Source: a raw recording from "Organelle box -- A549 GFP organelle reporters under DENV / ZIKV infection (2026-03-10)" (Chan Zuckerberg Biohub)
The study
Live A549 human lung adenocarcinoma cells, each well carrying one GFP-tagged organelle marker, were imaged in 3D every 6 h on a spinning-disk confocal in two uninfected wells, one Dengue-virus well and one Zika-virus well. Filming began a few hours after virus was added to the infected wells; the dose is not given.

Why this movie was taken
It is one field of uninfected control well B2, one of 31 uninfected fields with this marker (wells A2 and B2), for comparison with 16 Dengue (C2) and 16 Zika (D2) fields. It was not chosen for any event and may be uneventful. Left: GFP-tagged H2BC21, a chromatin marker, as a maximum projection that may miss part of the cells' depth; gamma 0.7, fixed contrast, brightest parts may saturate. Right: label-free phase reconstructed from brightfield, one plane. Scale 0.353 µm per pixel. Only 4 frames, at 0, 6, 12 and 18 h after the first frame, so cells can move, divide or detach unseen between frames. There is no infection reporter and no added correction for bleaching, drift or focus. Fields of one well may overlap and are not independent replicates.

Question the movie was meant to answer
Without virus, what do the chromatin, number, shape and arrangement of the cells look like over 18 h, and what, if anything, changes?

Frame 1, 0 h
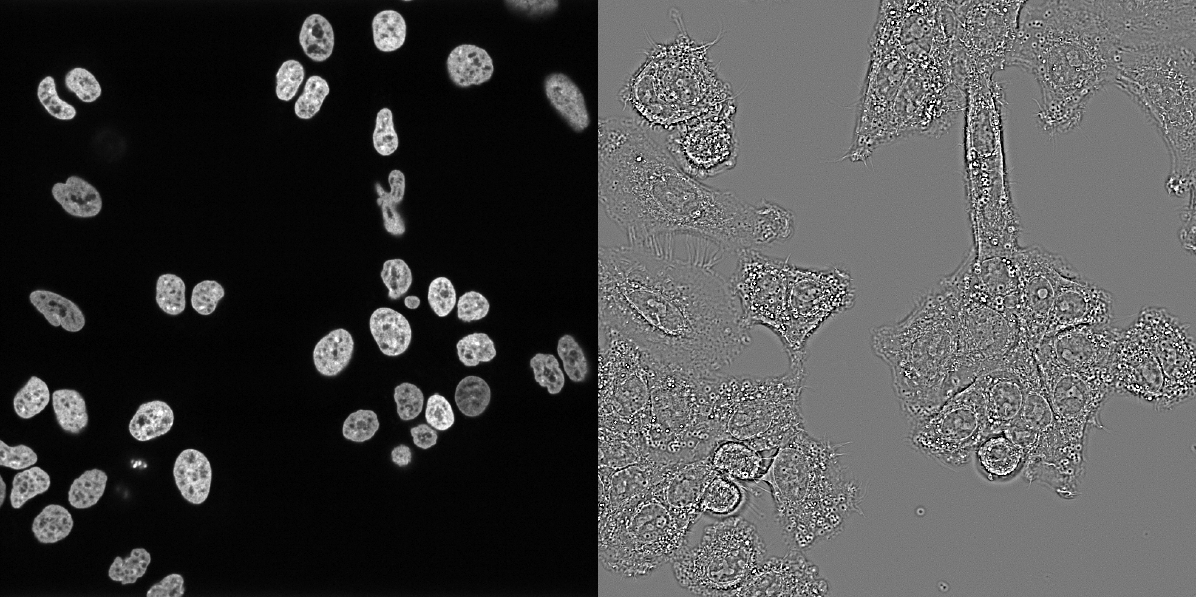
These A549 cells are lung adenocarcinoma cells that spread on the substrate and adhere to one another in epithelial islands. GFP-H2BC21, a core histone, packs into nucleosomes with DNA, so it reports where chromatin lies and how tightly it is compacted. Without virus, the expected activities are crawling, growth and division; this field sets that baseline for the Dengue and Zika wells.

Nearly all of the roughly 40 nuclei are in interphase: their chromatin is reticular and bounded by a smooth rim, with dark holes that are mostly nucleoli, where DNA is sparse. No clear metaphase plate or anaphase pair is visible. The cells form loose islands, leaving almost 40% of the field as open substrate, and fine fibres at one large cell's edge suggest recent retraction.

Nuclear shape is already abnormal in places, without infection. In the narrow cellular bridge joining two islands, one nucleus is elongated and another is twisted and lobed, probably from confinement or tension. Just below, a micronucleus-like body about 5 to 6 µm across lies beside an irregular nucleus; in cancer lines such bodies often follow chromosome missegregation. Two adjoining rounded cells in the left island contain only compact specks or very faint H2B signal, so they may be dying, or in late mitosis with chromosomes above the imaged depth. A third rounded cell, in the upper left island, shows only a dim nuclear haze, so tall cells in this field can indeed hold chromatin out of range.

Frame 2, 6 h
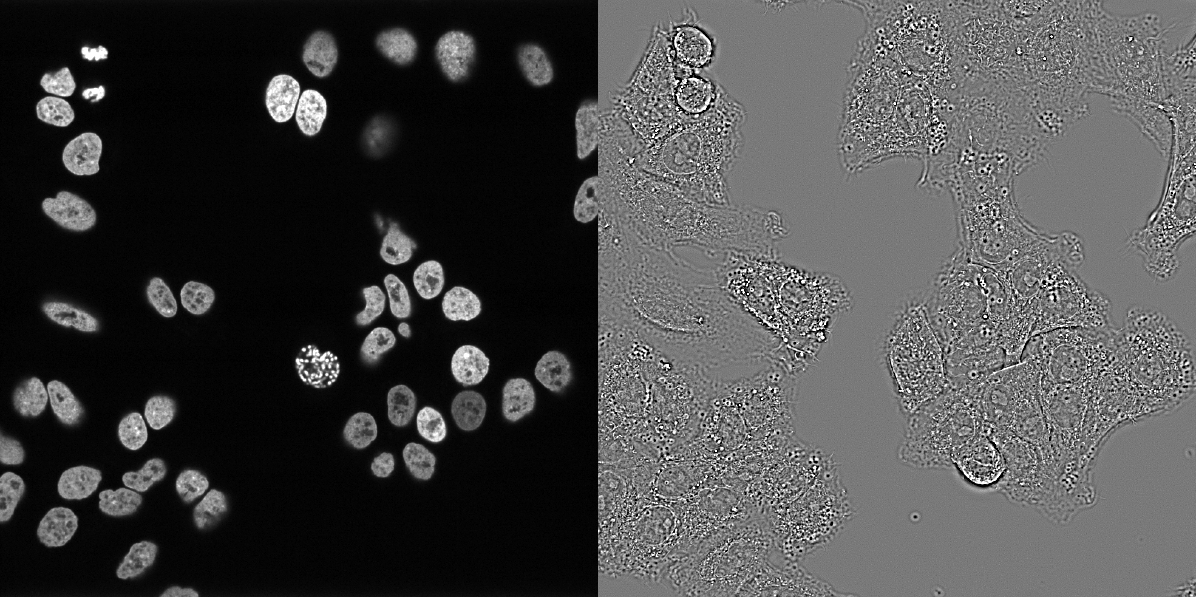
The uninfected cells are actively cycling, and several stages of mitosis now show. In the upper left island, two rounded neighbours each hold a dense, compact chromatin mass about 14 µm apart, fitting late anaphase or telophase. At the left edge of the right island, one nucleus has condensed its chromatin into many bright clumps while its cell stays spread. This suggests prophase, before rounding, though abnormal condensation is possible.

Other divisions passed unseen. Three of the largest nuclei, two in the left island and one in the right, have each probably been replaced by two smaller ones carrying roughly 0.3 to 0.5 of the earlier H2B signal apiece, as expected when a replicated genome is shared. A bright pair at the right island's upper left has instead enlarged and gained about 1.6-fold in H2B signal, fitting DNA replication before division. The two rounded cells in the left island have gone without visible debris, and two small, indented nuclei now lie where they were. The earlier suggestion of death is therefore weaker: they were more likely finishing mitosis.

Cells have broadened the bridge, and its twisted nucleus now seems more compact with a trailing lobe, as expected if confinement eased. The micronucleus-like body persists. So does the rounded cell at the right island's lower edge, which retains a small interphase-like nucleus and so is probably poorly attached rather than mitotic.

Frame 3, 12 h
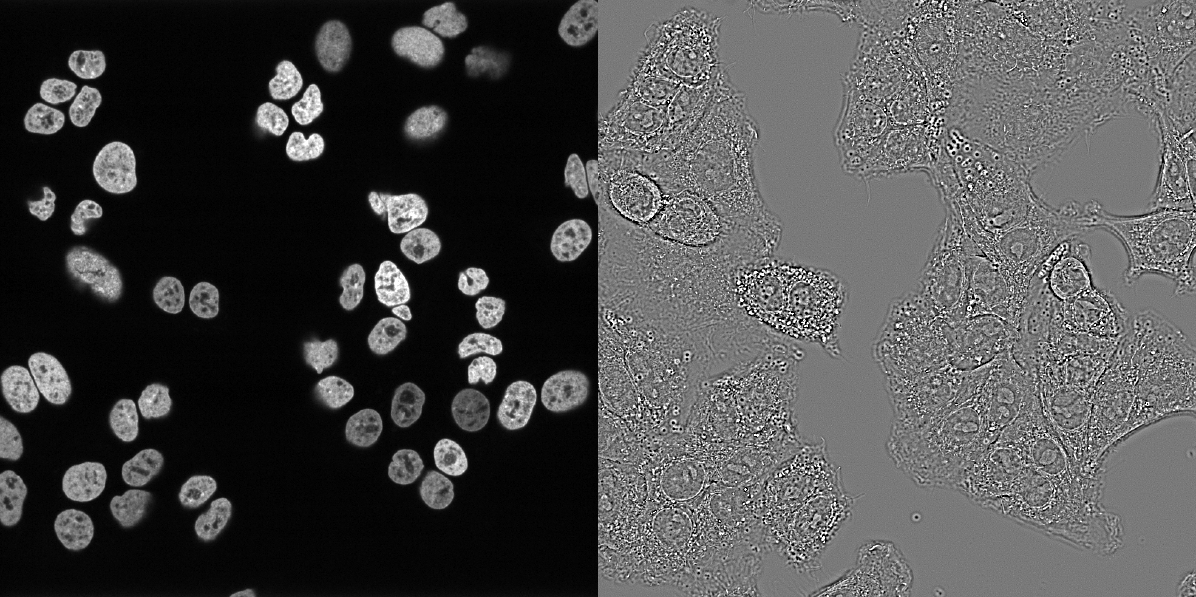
The uninfected cells have kept dividing, raising the count from just under 50 nuclei to about 55. The chromatin masses read as late anaphase or telophase have given way to two interphase nuclei in spread cells, confirming that division. Two nuclei now lie where the clumped nucleus was, supporting prophase over abnormal condensation.

Other divisions passed unseen. The bright pair that had gained H2B has become four nuclei, and two nuclei farther down have probably been replaced by a column of four small, notched ones. Two rounded neighbours in the left island also hold small, indented nuclei, fitting early G1 daughters still respreading, with chromatin decondensing and nuclei regrowing.

The rounded cell at the right island's lower edge has apparently flattened, so it was viable rather than lastingly poorly attached. The micronucleus-like body and the bridge nucleus's lobe persist, but both abnormal cells have changed. The irregular nucleus beside the micronucleus has enlarged by nearly half and roughly doubled its H2B signal, and the bridge nucleus has brightened similarly, while the typical nucleus in the field barely changed. Both have probably replicated their DNA and neared mitosis, although the bridge nucleus was partly out of focus before. Nuclear abnormality here coexists with apparent cell-cycle progress, without virus.

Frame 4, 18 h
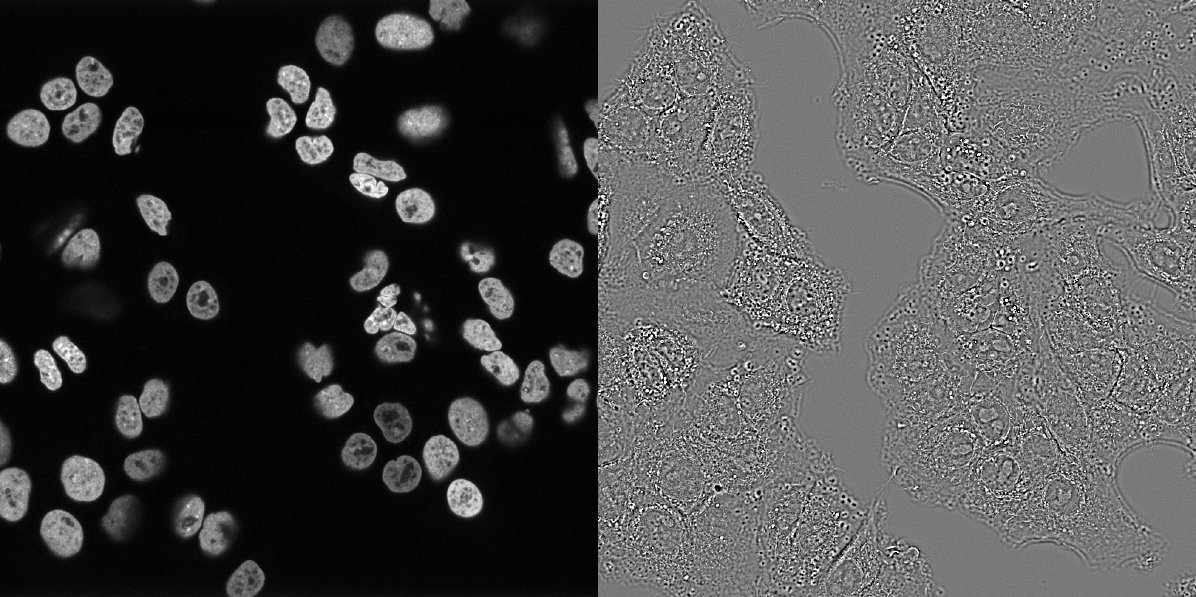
The clearest change is that the cell with the irregular nucleus and micronucleus-like body now appears to have divided unequally. In its place lies a cluster of lobed bodies, with faint, out-of-focus H2B specks alongside. Label-free phase shows what looks like a cell border running through the cluster: most lobes lie in one cell, while a small triangular body and, apparently, the specks lie in the next. The larger pieces keep sharp rims, reticular chromatin and dark holes rather than the smooth, dense chromatin of apoptosis, and together hold about three-quarters of the earlier H2B signal. This favors an unseen, faulty mitosis in a cell that had probably just replicated its DNA, with nuclear envelopes reforming around missegregated chromosomes. Early death remains possible, the triangular body may be the old micronucleus, and the specks may come from another cell.

The bridge nucleus and its lobe have probably been replaced by two adjoining nuclei, one still lobed; together they hold nearly the same H2B signal, as expected if it divided. Elsewhere, most of the column's nuclei are larger and smoother, supporting G1 regrowth, and the two rounded left-island cells have apparently flattened. In the left island, one large nucleus has probably given way to two small, bright, parallel nuclei that share its signal, another recent division. About 60 nuclei are now visible, though migration across the field edges may contribute. Spreading and division have cut open substrate from almost 40% of the field at the start to about 16%, narrowing the gap between islands.

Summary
These uninfected A549 cells formed adherent islands that grew by division and spread into open substrate, while GFP-H2BC21 reported their chromatin state. At 0 h nearly all of about 40 nuclei were in interphase, with reticular chromatin and dark, mostly nucleolar holes. At 6 h one pair of rounded cells was in probable late anaphase or telophase, a clumped nucleus fitted prophase, and three large nuclei had probably already been replaced by smaller pairs sharing their H2B signal. By 12 h pairs of interphase nuclei had replaced both mitotic figures, and small, notched nuclei elsewhere fitted early G1. By 18 h most of the column's nuclei had grown and smoothed as chromatin decondensed and nuclei expanded. Nuclear counts rose through just under 50 and about 55 to about 60, though migration may contribute.

Cells also crawled and respread: the narrow bridge broadened by 6 h, rounded cells flattened, and open substrate fell from almost 40% to about 16% of the field. One irregular nucleus with a micronucleus-like neighbour roughly doubled its H2B signal by 12 h and had become a cluster of lobed bodies by 18 h, apparently split between two cells, probably after faulty mitosis.

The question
The movie answers this partly. Without virus, most chromatin stays reticular and interphase-like in all four frames, nuclear number rises about 1.5-fold, and cells remain spread in islands that widen and approach one another. Mitosis is direct at 6 h; its products appear at 6, 12 and 18 h. Lobed, twisted, micronucleus-like and fragmented nuclei also occur, so none alone would indicate infection; another field of this uninfected well holds a nucleus ringed by small bodies from 6 to 18 h. Most cells look viable, and no death is established, but unseen detachment remains possible. Six-hour gaps prevent measuring division or death rates. Two other uninfected fields also gained nuclei (about 1.4- and 1.6-fold) and lost open substrate, but three fields cannot establish the range of normal behaviour, and nothing here shows how Dengue or Zika wells differ.

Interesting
1. The micronucleus-like body persisted to 12 h, beside a nucleus that was gaining H2B, before lobed nuclei unequally divided by a cell border appeared there at 18 h. Chromosome missegregation could recur in such a lineage; in PtK1 cells, micronuclear chromosomes often missegregate at the next mitosis [PMC6505630]. Confidence is moderate for the abnormality, low to moderate for faulty mitosis. Imaging every 5 minutes with lamin and centromere markers would separate it from nuclear rupture or death.

2. Adjacent nuclei seem to divide together: both members of the bright pair gained H2B by 6 h and became four nuclei by 12 h, and probably so did the pair behind the column. They may be sisters sharing inherited cell-cycle timing; in a colon cancer line, sisters' intermitotic times correlate strongly [PMC6299096]. Confidence is moderate for joint division, low for kinship. Lineage tracking with a FUCCI reporter, comparing sisters with unrelated neighbours, would test this.

3. Two nuclei in a compact, granular cell patch beside the left island stayed paired and apparently undivided at all four times. Neither enlarged overall, and their H2B signal fell by roughly 40% rather than rising, so replication is not apparent, although bleaching or focus may contribute to the fall. They could belong to a binucleate cell after failed cytokinesis, or to two slowly cycling or arrested neighbours. Confidence is low. A membrane marker would reveal any boundary, and EdU would test for DNA synthesis.

